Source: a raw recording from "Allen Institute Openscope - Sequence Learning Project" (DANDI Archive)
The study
Head-fixed mice on a running wheel passively watch three 2 s greyscale natural movie clips (A, B, C) while two-photon microscopy images four visual cortical areas at two depths each. Random-order sessions come before and after training sessions, in which A-B-C repeats for 50 min, then 20 min of random order. It asks whether cortical neurons come to predict a learned sequence, and whether this is common to several areas.

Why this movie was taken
It is one recording of many, not chosen for what it shows. Female mouse 703102 (136 days; Cux2-CreERT2;Camk2a-tTA;Ai93) expresses GCaMP6f in upper-layer excitatory neurons, brighter when a cell fires. Posteromedial visual cortex (PM), 183 µm deep, 35 min into a training session (repeats 348-358 of 500; one earlier training session on record). Left: fluorescence, fixed contrast. Right: the same field as dF/F over each pixel's median in this clip, 0 to +48%; steady brightness is removed and speckle is noise. 142 frames over 59.32 s, about 0.42 s apart, each averaging 4 raw frames; 1.21 µm per pixel; motion-corrected, smoothed. A starts at 0.8 s and every 6 s after; B and C follow at 2 s steps, without gaps. Running averages 5-28 cm/s per 3 s bin.

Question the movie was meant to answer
Which cells change in brightness, when, and is there any relation to the clips or running?

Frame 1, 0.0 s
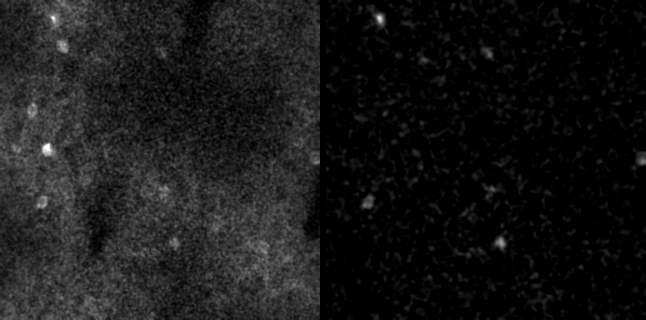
The cells here are layer 2/3 excitatory neurons of PM, a higher visual area that receives input from V1 and also from feedback and state-related pathways. When one fires, calcium enters through voltage-gated channels and binds GCaMP6f. Fluorescence rises quickly and decays over several hundred milliseconds, so each frame reports recent spiking, blurred over time. After about 350 repeats of A-B-C, the experiment can ask whether cells respond to the images, anticipate the next clip or follow running; ten cycles in one minute can only hint at which.

Clip C is in its last 0.8 s, and activity is sparse, as is usual in layer 2/3. About five compact sources stand above their own medians: a small, intense one, two somata on either side of the dark, probably vascular shadow, a fainter soma and one cut by the field edge. Several somata are rings, because GCaMP stays largely out of the nucleus, a sign of healthy cells. The brightest cell in raw fluorescence is silent in dF/F, so its glow is steady, probably from high expression or a filled nucleus rather than a burst now. Most labelled tissue is diffuse neuropil at baseline. One frame cannot tie these cells to C or to running.

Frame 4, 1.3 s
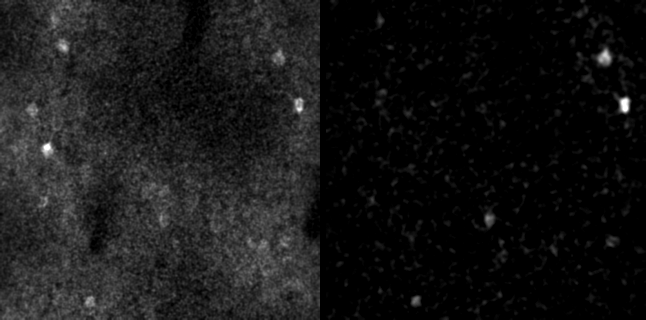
Over the change from C to A, the active set of layer 2/3 neurons turns over almost completely, so a different handful of cells carries the activity from moment to moment. Late in C, the small intense source, the lower central soma and a neighbouring central soma rise to a peak at 0.4 s. Another soma between those two peaks at 0.8 s, close to A's onset, and has about halved by 1.3 s. Declines within two or three frames fit GCaMP6f decay after brief bursts.

About half a second into A, two neurons near the edge of the field switch on together. The stronger shows a dark nucleus inside a bright cytoplasm, and both were at baseline one frame earlier. Another soma also appears low in the field. Visual latency plus indicator rise fits a response to A, but running or chance coactivation could do the same. If A drives these cells, they should return near 7.3 s. A faint field-wide lift at 0.8 s is as strong in the vessel shadows as in the tissue, so it is probably stray light from the stimulus screen rather than neural.

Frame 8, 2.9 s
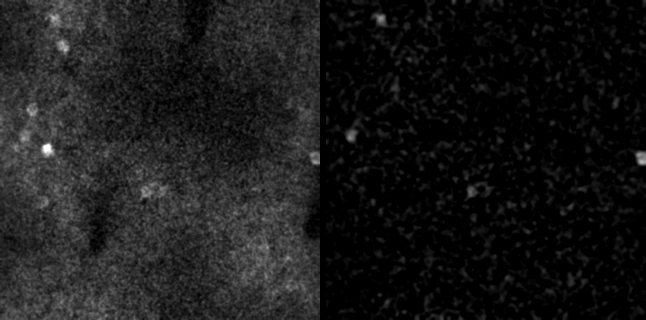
Layer 2/3 activity passes through a succession of cells during clip A rather than one sustained group responding throughout. The pair that fired early in A is falling by 1.7 s, as a neighbour of the stronger cell comes up. The central soma that had peaked at A's onset brightens a second time at 1.7 s, so it probably fired two bursts within about a second. A second central soma, ring-shaped, then goes from baseline to the top of the dF/F scale by 2.1 s, stays strong at 2.5 s and is mostly down by 2.9 s, so it probably fired a short burst and stopped. A cell cut by the field edge, already dimly up in late C at the start, follows at 2.5 s.

Natural movies change constantly, so different moments of A could drive different cells; late activity could also anticipate B, or be spontaneous. Stimulus-locked or predictive firing should recur near 8.1 s for the ring-shaped central cell and 8.5 s for the edge cell. A soma rising at 2.9 s is probably too early to be driven by B, which began at 2.8 s.

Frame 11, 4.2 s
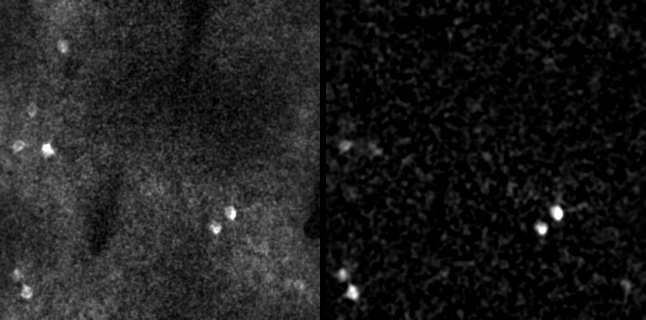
Early in clip B a new and stronger set of layer 2/3 neurons takes over, while the cells lit at 2.9 s fall back. About 0.6 s after B's onset, four somata, spread across the field, rise together by 3.4 s. One is the steadily bright cell, whose thin processes, probably proximal dendrites, brighten with it. It is nearly back at its median by 4.2 s, so high expression or a filled nucleus has not stopped it from signalling activity.

The set is then partly replaced: a soma between the centre and the field edge switches on at 3.8 s, its neighbour joins at 4.2 s, and another soma appears beside a fading member of the first group. This staggering fits cells preferring different moments of B, but local shared input, running or chance could also produce it. Driven or predictive cells should recur near 9.4 s (first group) and 9.8 and 10.2 s (neighbouring pair).

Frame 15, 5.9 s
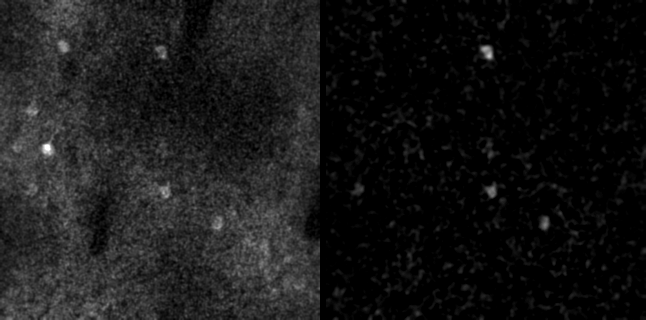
The B-to-C boundary brings another handover between layer 2/3 neurons. In late B, one of the neighbouring pair stays strong and a soma beside the steadily bright cell peaks at 4.6 s; both are fading by 5.0 s. Intense activity then appears beside the pair's brighter member, about 7 µm from its fading partner, while a dimmer central soma also comes up. The unmoved neighbour argues against tissue motion, so this is probably an overlapping cell rather than a second burst. Appearing just 0.2 s after C's onset, it could reflect late B, a fast response to C or anticipation.

The offset cell is still strong at 5.5 s, when a different central soma peaks, and both fade as one near the upper shadow strengthens through 5.9 s. That timing fits preferences for different moments of C, though running remains possible. A field-wide dimming at 5.9 s, probably a change in stray screen light, may exaggerate the fades, but not this rise.

This is nearly one cycle after the opening frame, yet its small, intense source is not evident; if C-locked, it should peak near 6.4 s.

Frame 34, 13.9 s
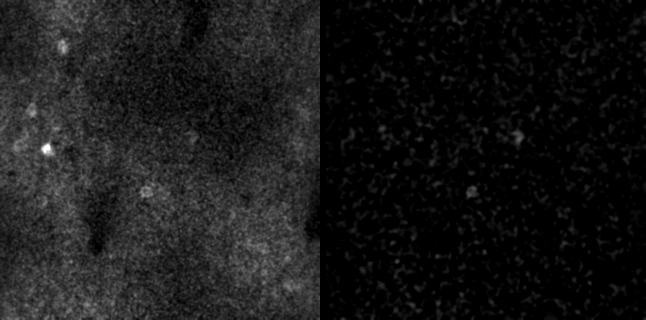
Much of the layer 2/3 sequence now repeats with the clips. The central ring-shaped cell saturates at 8.0 s, 1.2 s into A, as in the first cycle. In B, one member of the earlier early-B group returns at 9.3 s, the soma between centre and field edge at 10.1 s, and the one beside the steadily bright cell at 10.5 s. The offset neighbour is up at 10.9 s, as C starts, and the central C cell at 11.4 s. That is close to the previous cycle's order and timing, and it supports two overlapping cells. Two further cells brighten at both C-to-A changes, near 6.7 and 12.6 s. Reactivation in order and at matching phases favours clip-locked input, though it cannot separate visual drive from learned prediction.

Other activity is less reliable. The pair that fired early in A does not return near 7.3 s, nor the edge cell near 8.5 s, nor the small source at 6.4 s; the steadily bright cell shows no clear rise at 9.3 s. An intense left-side soma at 11.4–11.8 s had no match one cycle earlier. Running stayed at 22–24 cm/s here, so a large change in speed does not explain these differences; adaptation, arousal or chance could. At 13.9 s, 1.1 s into A, the ring-shaped cell is weakly up, perhaps at the start of its next burst.

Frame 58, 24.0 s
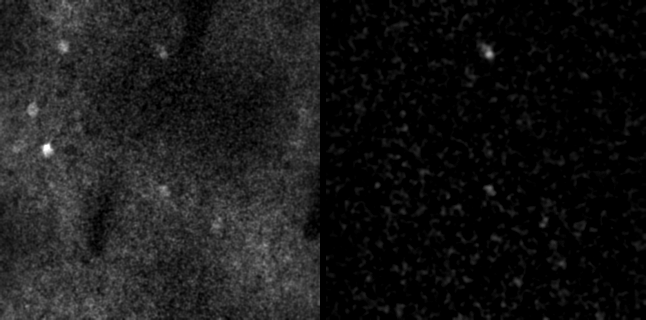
Layer 2/3 neurons in PM keep replaying parts of the same sequence, cycle after cycle. The central ring-shaped cell saturates at 14.3 s and again, alone, at 20.2 s, 1.4–1.5 s into A and close to its phase at 2.1 and 8.0 s.

Almost no cell is active just after B begins, at 21.0 s, but one soma comes up weakly at 21.5 s, as it did in early B at 3.4, 9.3 and 15.6 s. The overlapping cells between centre and edge then fire in their usual order: one is intense in mid-B at 21.9 s, and its offset neighbour 0.3 s into C. The other member of the neighbouring pair, missing from the two previous cycles, is intense again at 22.3 s, and the soma beside the steadily bright cell returns late in B. About 1.3 s into C, at both 18.1 and 24.0 s, the cell near the upper shadow, a central cell and, faintly, the offset neighbour are up; a strong edge cell joins only in the first of these cycles, peaking at 17.7 s.

Fixed timing with variable gain suggests clip-locked input modulated by brain state or adaptation. Running held at 20–24 cm/s, so it neither sets a 6 s rhythm nor obviously explains cells that drop out. Fixed order cannot separate visual drive from prediction.

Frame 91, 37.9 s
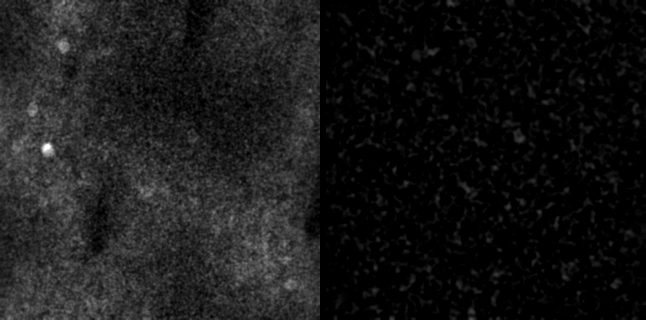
The layer 2/3 sequence is partly reshuffled while the mouse slows, then returns as it speeds up. Running falls to 11 cm/s at 24–27 s and 5 cm/s at 27–30 s. One of the two cells that fired early in the first A, when the mouse was also slow (8 cm/s), fires strongly again at 25.2 s. The central ring-shaped A cell bursts at 26.1 s as usual. In the following B, the cell between centre and edge is weak and its neighbour and the soma beside the steadily bright cell are nearly silent, while two somata rarely seen before are intense at 27.8 s. In C the offset neighbour is missing and the left-side soma stays at the top of the scale from 29.0 to 29.9 s, yet the central C cell and the edge cell respond strongly. Running-related state could suppress some cells and release others, since PM contains cells tuned positively and negatively to running (PMC8967903), but one episode could be chance.

With running back at 19–25 cm/s, the A cell saturates at 32.0 s and is still bright as B starts. The neighbouring pair fires strongly at 34.1 s, mid-B, and by C's onset the stronger member has given way to its offset neighbour. The central, upper-shadow and edge cells follow in C.

At 37.9 s, 1.1 s into A, almost every cell is quiet. The A cell is barely above baseline, perhaps just before its burst.

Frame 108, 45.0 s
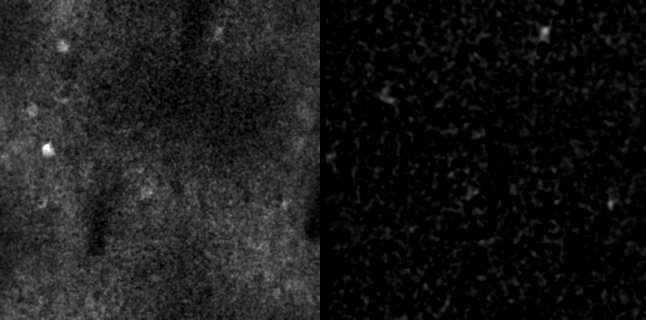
PM's layer 2/3 neurons again stay sparse during A and become most active in late B and C. The central ring-shaped A cell skips neither cycle: it saturates at 38.3 s, 1.5 s into A, is at baseline by 39.1 s, and bursts again at 44.2 s. The near-silence of 37.9 s was therefore the moment before its burst.

The soma that favours early B is weakly up at 39.5 s. The compact cell between centre and edge fires at 40.0 s. At 40.4 s it is already fading, and its pair neighbour, about 20 µm away, is the cell that saturates. The soma beside the steadily bright cell returns, together with an intense low soma near the field edge that has fired in late B in almost every earlier cycle. By 0.4 s into C the offset, ring-shaped neighbour is intense, about 7 µm from the compact cell, so at least three neurons take turns across the B-to-C boundary here.

The central C cell peaks at 41.6 s with the edge cell, and the lower central soma late in C at 42.5 s, as at the opening seven cycles earlier. Only a few weak sources are up at 45.0 s, just after B's onset, as at 21.0 s. Running held at 23–25 cm/s. Clip-locking gains support; prediction remains untested.

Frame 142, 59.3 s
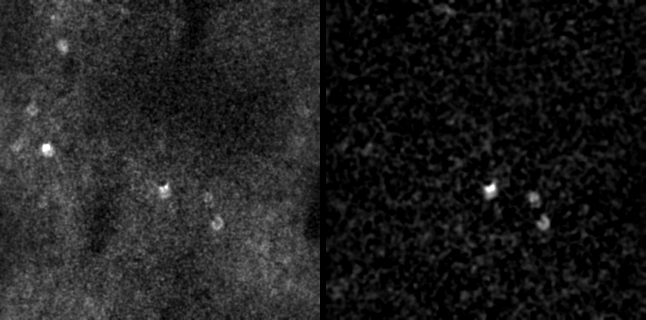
PM's layer 2/3 neurons end the minute still replaying the sequence, after a second reshuffle as running briefly slows. The mouse averages 7 cm/s at 45–48 s. The B cell between centre and edge is weaker than usual, and its pair neighbour and offset C neighbour do not appear. Instead the left-side soma is saturated from 47.1 to 48.0 s and a low soma joins it, both intense during the earlier slow spell; the central C cell responds normally. That repeat makes a link to running-related state more plausible, though the left-side soma also fired once at full speed, near 11.4 s.

With running at 20–27 cm/s, the ring-shaped A cell saturates near 50.5 s and again, alone, at 56.4 s, 1.6 s into A, and is faint 0.8 s later, fitting a brief burst. Early B is nearly silent at 57.2 s. The compact cell then fires in mid-B, the soma beside the steadily bright cell late in B, and 0.5 s into C the offset, ring-shaped neighbour takes over, more weakly than at 53.4 s, with the central C cell.

The edge cell peaks at 53.8 s but was absent from the previous C, so it is an optional responder; the movie ends too early in the last C to judge it. The steadily bright cell rises late in C at 54.3 s, whereas its first rise was in early B, which argues against strict clip-locking; internal state could drive it.

Recurrence over ten cycles supports clip-locked input with variable gain. Fixed order alone cannot separate visual drive from learned prediction.

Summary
Layer 2/3 excitatory neurons in PM fire sparsely, and GCaMP6f reports their spikes as fluorescence blurred over several hundred milliseconds. Over ten A-B-C cycles, short-lived groups of cells replaced one another in a partly repeatable order; about 17 sources came back at their own phase in at least five of nine complete cycles. The central ring-shaped A cell was the most reliable: it fired in all ten cycles, first reaching the top of the scale 1.2–1.6 s after A began, for one to three frames, with no clear relation of strength to running speed.

The start of B was often quiet (21.0, 45.0 s), although one soma fired weakly about 0.4–0.8 s into most Bs. A compact cell between centre and field edge fired in mid-B, somata beside the steadily bright cell and low in the field late in B, and an offset neighbour took over around C's onset (10.1–10.9, 21.9–23.1, 34.1–34.9, 40.0–41.2 s), with a central C cell following in every cycle. Other cells were optional: the edge cell joined C in only about half of the cycles. The whole field also brightened and dimmed with the clips, as much in vessel shadows as in tissue, so that part is probably stray screen light; the compact cells stand out from their surroundings and are not explained by it.

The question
For the clips the answer is yes: many cells keep the 6 s rhythm, the A cell to within about one frame. The fixed order here cannot separate visual drive from learned prediction, but a random-order recording of the same mouse 12 days later, with the same cells in view and the mouse stationary, helps. There the A cell fired clearly in five of nine presentations of A and the central C cell in seven of nine of C, whatever came before, including another copy of the same clip or, for C, grey; the B cell fired in all three Bs. None of the three responded clearly to other clips or grey. So these responses need neither the learned order nor running, and visual drive is the simplest cause. That recording followed training, so it cannot show what training changed, and anticipation in other cells is not excluded.

For running the answer is only suggestive. Two slow spells (24–30 and 45–48 s, 5–11 cm/s against mostly 19–28) coincided with weaker B cells, a missing offset neighbour and strong firing of a left-side soma, while the A and central C cells were spared. Two spells in one minute, seen only as 3 s averages, cannot prove a link.

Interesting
1. Slowing seems to change which cells join in, not the rhythm. Other work finds PM cells tuned both positively and negatively to running (PMC8967903). I am moderately unsure, because the left-side soma also fired near 11.4 s at 22 cm/s, and the B cell responded well in the later stationary recording, so arousal or the change in speed may matter more than speed. Test with the whole session's frame-aligned speed and pupil traces at matched clip phases.

2. Two cells about 7 µm apart, probably overlapping in depth, hand over across the B-to-C boundary, the second within about 0.1–0.4 s of C's onset. In the later random-order recording the second also responded, weakly, soon after C when C followed grey or A, which favours fast drive by C over late B or anticipation. I am confident of the recurrence and moderately sure of the cause, since signal from the first cell may leak into the second. Test by omitting C after B, with demixed traces and faster frames.

3. The steadily bright cell, whose filled centre suggests GCaMP in the nucleus, still signals transients, but in different phases (early B near 3.4 s, late C near 54.3 s). It may follow internal signals. I am unsure, with two events seen. Test by correlating its full-session trace with clips, running and pupil size, and by checking nuclear filling at high magnification.

